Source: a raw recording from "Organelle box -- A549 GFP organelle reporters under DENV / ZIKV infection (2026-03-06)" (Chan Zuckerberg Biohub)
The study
Live human lung adenocarcinoma cells (A549), each well carrying one GFP-tagged organelle marker, are imaged in 3D on a spinning-disk confocal every 6 h, with Dengue virus, with Zika virus or uninfected (two control wells). The collection records organelles and label-free cell structure over time under these conditions.

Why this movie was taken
It is one of nine Zika fields for this marker, all from well D5; fields of one well may overlap and are not independent replicates. Nobody chose it for what it shows. Left: GFP-tagged ATP1B3, a plasma membrane marker, as a maximum projection that may not span the whole cell depth, shown reduced in size with gamma 0.7 and fixed contrast; the brightest parts can saturate. Right: one plane of label-free phase, reconstructed from brightfield. Scale 0.353 µm per pixel. There are only 4 frames, 0, 6, 12 and 18 h after the first; virus was added a few hours before filming, dose not given. No channel reports which cells are infected. Cells can move, divide or detach unseen between frames. Bleaching, drift and focus are uncorrected.

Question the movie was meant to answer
Do the ATP1B3 signal and the shape, number or arrangement of the cells change over 18 h in a Zika-exposed well, and if so, how?

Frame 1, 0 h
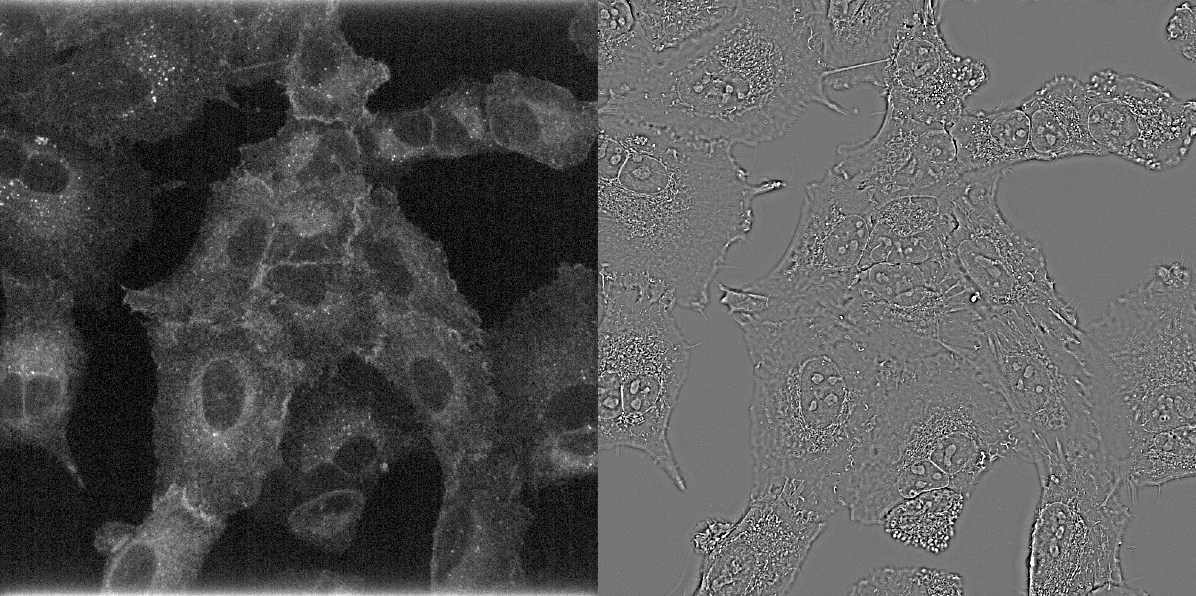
These A549 lung epithelial cells carry GFP on ATP1B3, the β3 subunit of the sodium-potassium pump. The β subunit helps the catalytic α subunit fold, leave the ER and reach the plasma membrane, where the pump exports sodium and imports potassium, supporting membrane potential and cell volume. Zika virus, known from other work to replicate on and bud into the ER, could disturb this delivery route or eventually kill cells; the series asks whether marker and cell arrangement change after exposure.

At this first time point the cells are mostly well spread, joined in a loose island with bare substrate around it. ATP1B3 marks contacts between neighbours as bright seams, probably because two membranes lie face to face and edge-on, and a fainter haze across cell bodies reflects surface membrane seen flat plus internal pools. Signal ringing dark nuclei probably includes protein in the ER and Golgi, while puncta near some nuclei are probably endosomes or lysosomes. Phase shows intact nuclei with distinct nucleoli and granular cytoplasm. One small, compact, granular cell at the island's lower edge stands out, but its cause is unclear. Marker brightness varies between cells, and nothing here identifies infected ones; this is also a post-exposure baseline, not an uninfected one.

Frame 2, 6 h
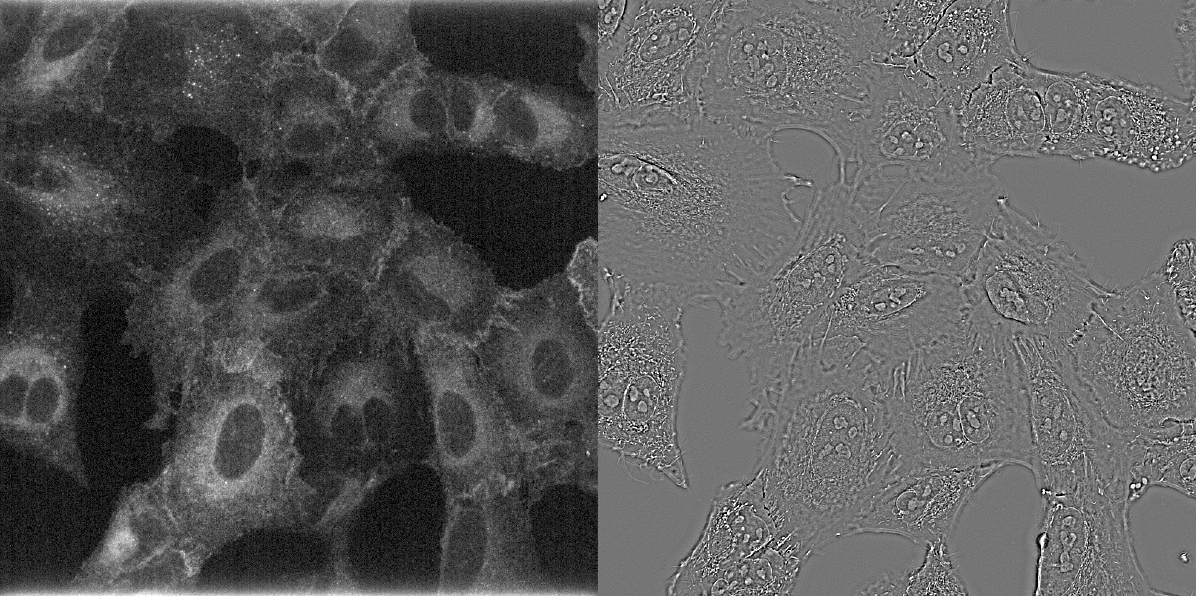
The island is still remodelling as a living, motile epithelium: cells on either side have spread inward, and bare substrate has shrunk from roughly 18% to 13% of the field. The cell on the right, which already touched the island's flank, now joins it along a ragged ATP1B3 seam, probably where protrusions from both cells overlap. In the centre, the straight seams have become fainter and less continuous as cells shifted, so contacts were probably rearranged rather than pump lost from the membrane.

The compact cell noted earlier is no longer seen; a flatter cell with a clear nucleus occupies about the same place. If it is the same cell, it has respread, which argues against it having been dying.

Several cells show stronger perinuclear haze, and some show fewer bright puncta. In two the haze is already one-sided: a dense patch beside a nucleus in a lower-left cell, and a crescent capping the paired nuclei of a central cell. More ATP1B3 in the ER and Golgi, or less in endosomes, could explain this, as could a thicker cell centre or altered focus. Phase shows intact nuclei and no widespread rounding, so there is no clear Zika-induced damage yet.

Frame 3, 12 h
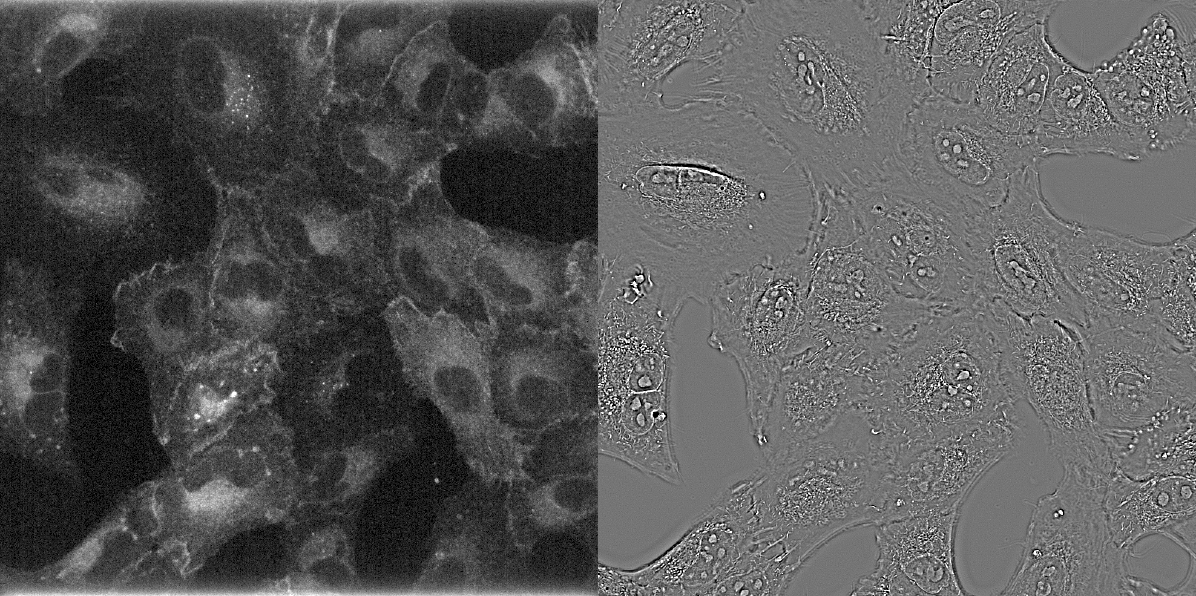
The cells keep migrating and tightening the island: the upper-left hole between large, flat cells has closed, and the right-hand gap is smaller, its edge now a smooth concave arc, probably under actomyosin tension. Contacts are not all stable, however. Nearer the upper-left corner a small new gap has opened where cells were continuous at 6 h, with fine retraction fibres at its rim, so adhesion gave way locally even as the sheet spread. More nuclei crowd the right side; migration or unseen division could explain this. ATP1B3 still marks new ragged contacts and free edges, so a surface pool persists.

Inside several more cells, the diffuse ATP1B3 haze has gathered into a one-sided patch beside the nucleus, in places where the nucleus looks indented. This is probably ER or Golgi pump, or simply a thicker cell centre. Zika is known to concentrate ER beside the nucleus (PMC10754076), but polarised migrating cells can look similar. One cell left of centre holds bright internal clumps, perhaps retained or endocytosed pump; its 6 h identity is uncertain. Nuclei remain intact, without widespread rounding, so the change is mainly rearrangement rather than evident cell death.

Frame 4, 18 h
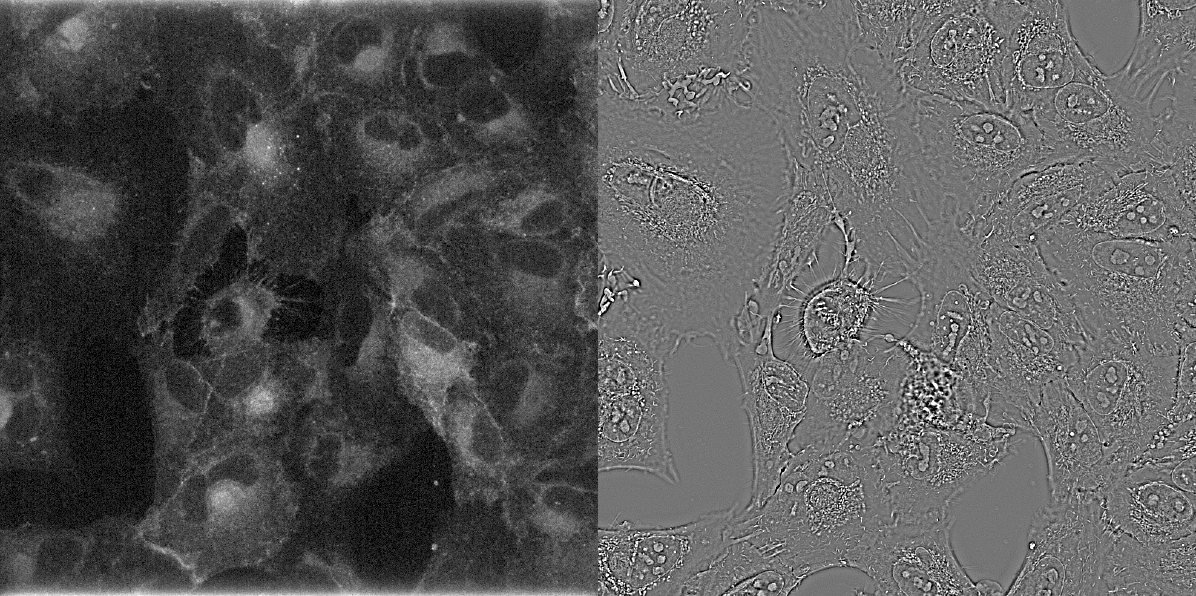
The sheet is now doing two opposite things: cells on the right have closed the large gap and the small upper-left gap has filled, while near the centre one cell has pulled in, opening new holes in formerly continuous epithelium. Thin ATP1B3-bearing fibres still tether this cell across bare substrate, as expected when a cell contracts but its adhesions hold. Its nucleus still excludes the marker, so it is probably not in mid-mitosis. Cells in uninfected wells also retract onto such fibres and their holes can close within 6 h, so this need not be injury.

Close by, phase shows a dark, vacuole-filled mass, probably a dying cell or its remains, about where a cell with paired nuclei lay at 12 h. No nucleus can be made out in it, and ATP1B3 there is no stronger than in flat neighbours. Zika can cause such vacuolation (PMC6971992), but ordinary death can look similar.

The perinuclear haze now forms compact, rounded patches of about 70 to 130 µm² in several cells, some against indented nuclei. Zika-concentrated ER in HeLa cells has a similar size (50 to 300 µm², PMC10754076), so ER or Golgi reorganisation is more likely, but infection is unproven. Elsewhere ATP1B3 still lines contacts. Two equally bright neighbours now sit where one bright cell was, perhaps after division. Damage is local, and its cause unresolved.

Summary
ATP1B3 is the β subunit of the sodium-potassium pump. It matures in the ER and Golgi before working at the plasma membrane, where the pump maintains ion gradients and cell volume. At 0 h, spread A549 cells formed a loose island, with ATP1B3 at contacts and in a fainter haze over cell bodies. By 6 h, cells had spread into the gaps, some older central seams had faded while a new ragged seam formed, and perinuclear haze was already one-sided in two cells. By 12 h, the upper-left hole had closed but a smaller gap had opened nearby; the right side was more crowded, and haze in more cells had gathered beside the nucleus. One cell held bright internal clumps. By 18 h, the large right-hand gap had closed and perinuclear signal formed compact patches in several cells. One central cell had retracted onto tethering fibres, opening holes, and a vacuole-filled mass lay nearby. The epithelium therefore kept spreading, with bare substrate falling from about 18% to 5% of the field, while internal membranes probably reorganised and damage appeared locally, late and without a proven cause.

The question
Partly answered. ATP1B3 shifted from contact seams and scattered puncta (0 h) toward one-sided perinuclear haze (from 6 h, commoner at 12 h) and compact patches (18 h), in several cells but not all. Contacts and edges stayed labelled, so surface marker was not lost altogether. Cells rearranged throughout and more nuclei occupied the right side by 12 to 18 h, through migration, division or both. Marked shape change was confined to the retracted cell and vacuolated mass at 18 h. Three uninfected fields from two wells help sort these changes. Spreading is ordinary: bare substrate there fell from 23 to 25% to 2 to 11%. Retraction onto fibres also occurs there and can reverse. Perinuclear haze occurs there too, but counts of dense patches or clumps went from 12 to 3, 5 to 4 and 15 to 7, against 0 to 4 here and rises of 1 to 16 and 9 to 15 in two other Zika fields. That makes patch formation the best candidate for a virus effect, though one field's rise comes largely from a few very bright cells. All Zika fields share one well, and nothing reports infection; focus, projection depth and bleaching also limit intensity comparisons.

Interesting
1. Compact perinuclear ATP1B3 patches, some beside indented nuclei (12 and 18 h), could be pump held in remodelled ER, Golgi accumulation or a thicker cell centre. They increase in the Zika fields compared and not in the uninfected ones. I am confident of the pattern, but not its identity. Test: co-stain for viral envelope or NS protein, ER and Golgi in 3D, in replicate wells with controls; glycosidase digestion would separate immature from mature ATP1B3.

2. The vacuolated mass (18 h) lies near the retracted cell, about where a cell with paired nuclei sat at 12 h. It could be virus-induced vacuolation or ordinary death, and the neighbour's retraction may be unrelated, since uninfected cells retract similarly. Confidence in a link is low. Test: film every few minutes with a membrane-integrity dye, a caspase reporter and a viral reporter.

3. Closely paired nuclei appear inside one ATP1B3 outline in a left-edge cell and a central cell. They may be binucleate cells, from failed cytokinesis or fusion, or overlapping neighbours; confidence is moderate. Both pairs were already adjacent at 0 h, and a similar pair appears in an uninfected field, so they need not be a response to virus. Test: mixed-colour nuclear and membrane labels, with counts in control wells.

